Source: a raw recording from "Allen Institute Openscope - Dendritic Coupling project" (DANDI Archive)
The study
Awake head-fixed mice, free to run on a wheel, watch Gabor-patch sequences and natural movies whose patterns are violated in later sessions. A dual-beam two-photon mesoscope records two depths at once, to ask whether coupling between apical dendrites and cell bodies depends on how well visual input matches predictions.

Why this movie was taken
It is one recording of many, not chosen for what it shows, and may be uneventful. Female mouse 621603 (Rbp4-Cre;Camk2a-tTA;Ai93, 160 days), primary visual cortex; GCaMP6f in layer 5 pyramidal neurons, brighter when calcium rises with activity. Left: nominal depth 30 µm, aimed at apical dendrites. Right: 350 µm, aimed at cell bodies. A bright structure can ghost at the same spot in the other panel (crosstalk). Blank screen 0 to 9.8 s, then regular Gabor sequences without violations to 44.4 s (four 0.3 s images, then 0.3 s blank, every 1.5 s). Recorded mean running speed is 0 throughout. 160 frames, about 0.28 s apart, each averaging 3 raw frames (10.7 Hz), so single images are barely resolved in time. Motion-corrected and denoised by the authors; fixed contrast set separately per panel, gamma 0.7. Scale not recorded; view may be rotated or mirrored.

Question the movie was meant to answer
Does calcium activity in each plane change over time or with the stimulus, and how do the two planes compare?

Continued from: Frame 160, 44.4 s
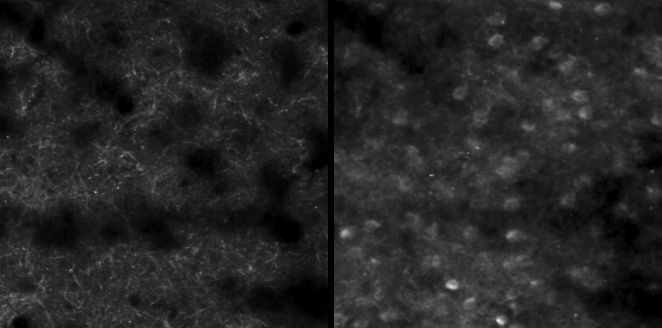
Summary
Layer 5 pyramidal neurons combine inputs to their basal dendrites and apical tufts. Spikes can invade the tuft, and tuft calcium spikes can promote bursts at the soma. Here both compartments show sparse, shifting calcium activity.

During the blank screen, somata and branches take turns firing. They cluster around 1.1, 3.6-4.2, 8.1 and 9.2-9.8 s with lulls between, so internal drive alone can activate both planes. The last rise starts before any image and carries into the Gabor sequences, where bright tuft branches cover the most area of the movie (near 10.9, 13.1 and 15.6 s). Smaller bursts follow near 18.4, 21.8 and 23.7 s, each recruiting mostly different somata and several arbors. Soma signals typically rise within a frame or two and fade over about a second, as expected for short bursts reported by GCaMP6f; some persist, probably through continued spiking.

Tufts quieten after about 24.6 s. Somata lead at 26.3-27.1 s while few branches are bright, and after about 29 s only isolated somata and short-lived branches activate. From about 30 s the set of visible somata also changes, probably because the tissue moves slowly in depth.

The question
Partly answered. Calcium clearly changes over time in both planes: bright branches cover about 1% of the tuft plane during the blank, 1.3% from 9.8 to 24.7 s, 0.4% from 24.7 to 29 s and under 0.1% afterwards. No stimulus locking was found. Activity in neither plane follows the 1.5 s cycle more than chance, and bursts from 13 to 27 s come about 2 to 3.6 s apart. The rise at the first onset began about a second earlier. Single presentations and 0.28 s frames could still hide weak, brief or cell-specific responses.

As populations, the planes rise and fall together, with no measurable lag at this frame rate. Crosstalk adds to this, but a copied branch has only about an eighth of its original brightness, so it probably does not explain all of it. The planes also part: tufts fade while somata peak at 11.7 s, and somata fire over quiet tufts at 16.8, 27.1 and 33.2 s. In sparsely labelled layer 5 cells of awake mouse visual cortex, nearly all tuft events appear at the soma, but about 40% of somatic events fade out before the tuft (PMC6974354), which would fit such moments. Coupling in single cells is not resolved here: no soma is matched to its tuft, and shared drive could synchronise both.

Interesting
1. A group of tuft dendrites, including a short thick branch, a long thin neighbour and a nearby horizontal branch, brightens together at 0.0 s, more weakly near 5.9 s, strongly again at 10.3-11.2 s and at 24.0 s, and is largely quiet at 16.5 s. They could be branches of one neuron or of a recurring ensemble. The recurrence is clear; its cause is uncertain. Correlate branches across the full session and trace them to their trunks in a volume stack.

2. Tufts become less active from about 24.6 s while single somata still flare (33.2, 41.6, 43.6 s). This could reflect adaptation, lower arousal or weaker feedback. The decline begins before the depth shift, so the shift did not start it, but it may add to the late quiet. Compare with pupil size and longer blank and Gabor blocks, and correct for depth with a volume stack.

3. Two compact somata stay bright from 0.0 to 44.4 s. They may express GCaMP strongly, hold high calcium or fire tonically. Their persistence is clear, the explanation a guess. Test with targeted electrical recording, calcium-independent excitation and later imaging for nuclear filling.

